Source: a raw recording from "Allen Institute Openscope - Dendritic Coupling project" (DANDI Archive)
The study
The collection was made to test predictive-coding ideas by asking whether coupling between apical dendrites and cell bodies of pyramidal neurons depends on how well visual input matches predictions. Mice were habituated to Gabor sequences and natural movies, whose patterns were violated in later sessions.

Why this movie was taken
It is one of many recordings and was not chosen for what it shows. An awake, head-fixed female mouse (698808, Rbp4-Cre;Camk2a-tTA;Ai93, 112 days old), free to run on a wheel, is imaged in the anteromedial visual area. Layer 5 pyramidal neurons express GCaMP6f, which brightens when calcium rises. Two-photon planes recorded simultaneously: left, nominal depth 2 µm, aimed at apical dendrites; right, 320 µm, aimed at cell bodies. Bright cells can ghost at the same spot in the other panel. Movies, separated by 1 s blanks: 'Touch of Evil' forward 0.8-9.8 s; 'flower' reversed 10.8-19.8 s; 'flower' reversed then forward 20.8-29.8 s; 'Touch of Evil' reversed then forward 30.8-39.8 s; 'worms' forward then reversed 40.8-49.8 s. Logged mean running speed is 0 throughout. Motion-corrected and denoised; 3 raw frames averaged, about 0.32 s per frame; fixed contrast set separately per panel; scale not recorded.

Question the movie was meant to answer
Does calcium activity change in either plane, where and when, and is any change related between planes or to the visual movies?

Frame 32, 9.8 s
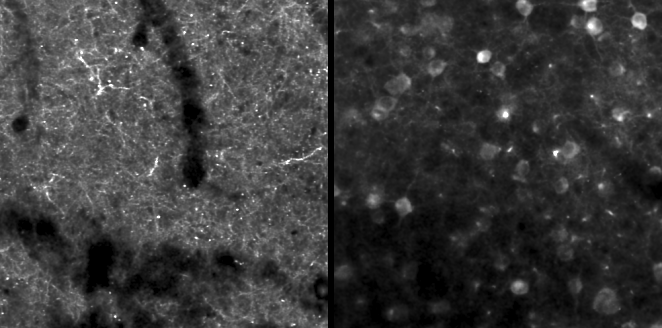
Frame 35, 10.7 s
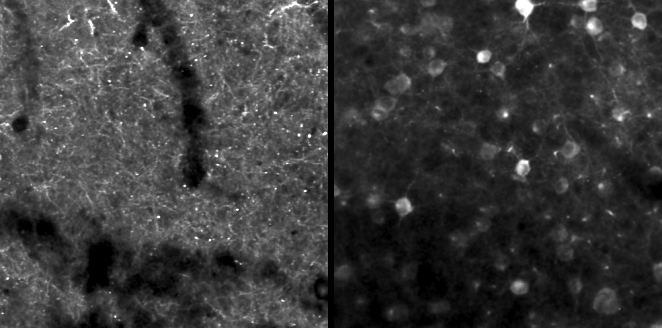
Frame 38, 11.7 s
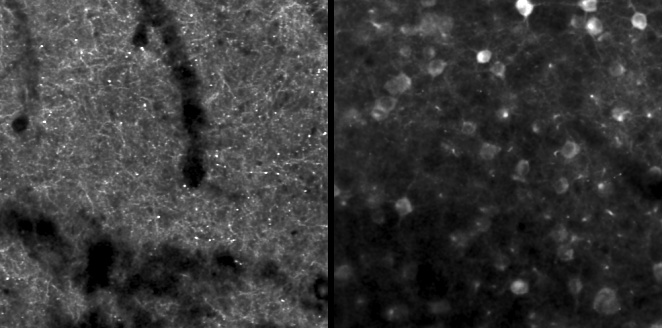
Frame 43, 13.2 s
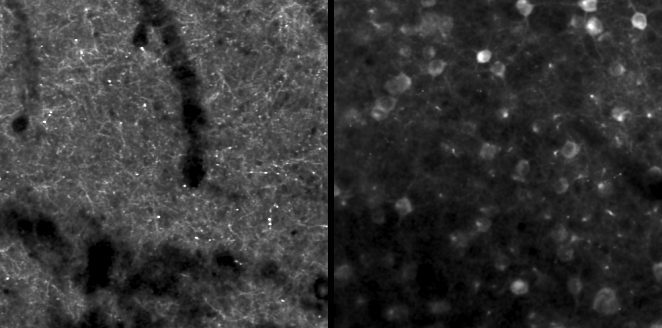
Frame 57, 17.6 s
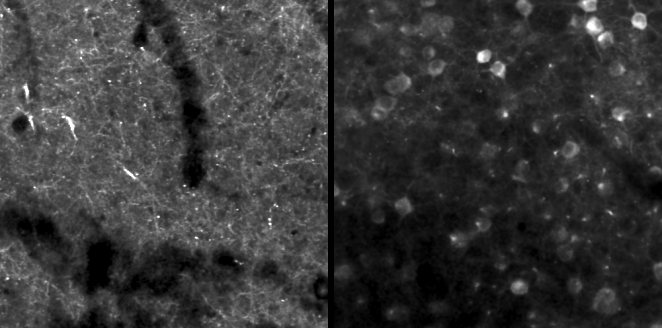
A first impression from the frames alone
Usually silent dendrites that adjoin one neuron's reliable branches light only in some of its events. The trunk spot nearly always recruits the same three superficial pieces. At 9.8 s and again at 44.8-45.1 s, tuft limbs next to the branched process light as well, and at 44.8 s a long stem that meets the lateral branch lights too. The notes read these as other cells that cross there. That reading needs sparse neurons to touch and co-fire at the same places, so conditional recruitment of extra limbs of one tuft deserves a test. Against it, the spot is as bright as anywhere at 49.5 s while these limbs stay dark, the 9.8 s tuft peaks one frame later than the stem at 44.8-45.1 s, and the 23.6 s branch lights while the spot is silent. If it is one cell, limb recruitment would be set by something other than trunk calcium, such as local input or dendritic inhibition. If it is several cells, their repeated co-firing is itself unexpected in such sparse activity.

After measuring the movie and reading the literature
Most "optional" dendrite branches probably belong to neighbouring neurons
Dendrite branches that seemed to join one neuron only now and then also light up when it is silent in five of eight cases, and the five near its tuft follow other bright spots in the deep layer, so most probably belong to neighbouring cells.

What could not be tested comes first: there is no z-stack or single-cell fill, so no junction between dendrites is proven or excluded in depth. The rest is correlation.

One layer 5 cell's trunk is a bright deep spot beside a ring-shaped soma, and four superficial pieces follow it (r 0.82-0.92). The first reader saw further limbs beside those pieces light at 9.8 s and 44.8 s, but stay dark at 49.5 s when the trunk is very bright, and asked whether one neuron recruits parts of its tuft conditionally. The brightenings and the dark limbs at 49.5 s are there.

Counted over 50 s, eight limbs give 18 clear peaks. The trunk is on in 12 and silent in 6, and five of the eight limbs fire at least once without it. At 30.3 s the long stem lights on both sides of its apparent junction while the lateral branch is dark, as expected of a crossing. The 23.6 s branch, as the reader noted, lights alone. The other three limbs do not pass threshold without the trunk; the diagonal limb's rise at 48 s is too small to count.

For the five limbs near the tuft, a different deep spot is on in 12 of 12 peaks, including all 3 with the trunk silent, and explains 49-80% of their variance against 8-18% for the trunk. With both busy periods removed, the match remains (r 0.50-0.92). In two more sessions of this mouse the diagonal limb fires with the trunk silent in 5 of 6 peaks and the oblique limb in 4 of 5; their other spots are on in 4 of 6 and 4 of 5. The three other mice cannot test these limbs.

Several measurements go the other way. The other spots often fire without their limb (for the oblique limb, 5 of 9 peaks are answered). The trunk still adds 7-9% of variance for two limbs. The left limb's two peaks both coincide with the trunk. Long stem, low limb and 23.6 s branch have no secure trunk. The spots were picked from this same movie.

The best reading is that neighbouring tufts share the plane, about 85-88% for most limbs and 75% for left and mid-left. Why the cells coincide is untested: superficial activity is at its 99th percentile at both moments, a measure that includes the limbs themselves, and two moments cannot show a link to the visual movies. A thin section seen in projection, with three frames averaged, can by itself make crossings look like branches. Work with sparse labelling in V1 reports coherent tufts and warns of just this contamination (PMC6974354). Nothing new in principle remains.

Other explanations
1) Conditional recruitment of S's own tuft limbs by local input or inhibition: about 8% for at least one limb other than left and mid-left, about 20% that it holds for one of those two. For: they adjoin in projection and, in 3 of 8 limbs, every counted peak here has S on. Against: 6 of 18 peaks with S silent, and the better deep match of tuft limbs.
2) Local spikes in S's limbs without its trunk: about 4%. S-silent firing alone would fit this; it does not explain why another deep spot is on in 12 of 12 tuft-limb peaks. For long stem, low limb and 23.6 s branch, which lack a secure partner, it is not excluded.
3) Crosstalk, motion or display: about 1%. Crosstalk exists (r 0.49-0.76 at the same x,y), but limbs and partners lie at different positions; drift at most 0.1 px.
4) Different cells co-firing above chance: undecided. Limb against S, shift p 0.00-0.07 for seven limbs, uncorrected; 6 of 7 correlate better with the deep active count, but that count includes their own partners. S itself against that count: r 0.21, p 0.125.

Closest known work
Nearest: PMC6974354 (opened). Sibling tuft branches of one sparsely labelled layer 5 neuron correlate at r 0.92, 3% of transients are branch-specific, and it warns that dendrites of other labelled neurons can pass for local signals. Same: pieces of one tuft fire together, a neighbour's do not. Differs: V1, reconstruction by z-stack, sparse labelling. Left as new here: nothing of principle, only another area and a simultaneous deep plane in which likely other trunks can be named.
PMC6821494 (opened): most dendritic transients coincide with global events; independent ones are rare but commoner in L5 tufts, and local amplitude modulation is possible. Precedent if the one-cell reading were right.
PMC10192216 (opened): earlier OpenScope data; highly correlated dendritic ROIs could be merged.
PMC10860604 (opened): earlier OpenScope study; somata and dendrites not from the same neurons.
PMC12121936 (opened): grouping ROIs of one neuron by correlation, shown on axons.
PMC4243555 (not opened; abstract): branch-specific inhibition by single interneurons, olfactory cortex.

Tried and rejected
S amplitude as the switch: S of 1174 (f32) and 1087 (f143) is no larger than 1250-1268 at f28 and f158, when the diagonal, vertical and oblique limbs and long stem stay dark; the left limb reaches 115 around f28. A trunk for the 23.6 s branch: none passes the null. A trunk for the long stem: processes at the lower edge (r 0.87-0.89) read 0 at f97, and (250,219), r 0.68, reads -60 at f142 while the stem is at 108. In my first version I said all the limb groups fire with S silent and gave about 92% for all; the event count in a check narrows this to 5 of 8. Projection, averaging, excerpting: an optical section only about one plane thick, shown in 2D, makes crossings look like branch points, so it can by itself produce the 'adjoining' appearance; shrinking from 496 to 328 px adds to this. Averaging 3 raw frames (0.32 s) merges near-coincident events into one frame, so one-frame differences in peak time are weak evidence. A 50 s excerpt gives 1-4 peaks per limb, so 'usually silent' and rare co-firing may be sampling. Denoising by the authors could also share signal between neighbours; not testable here.

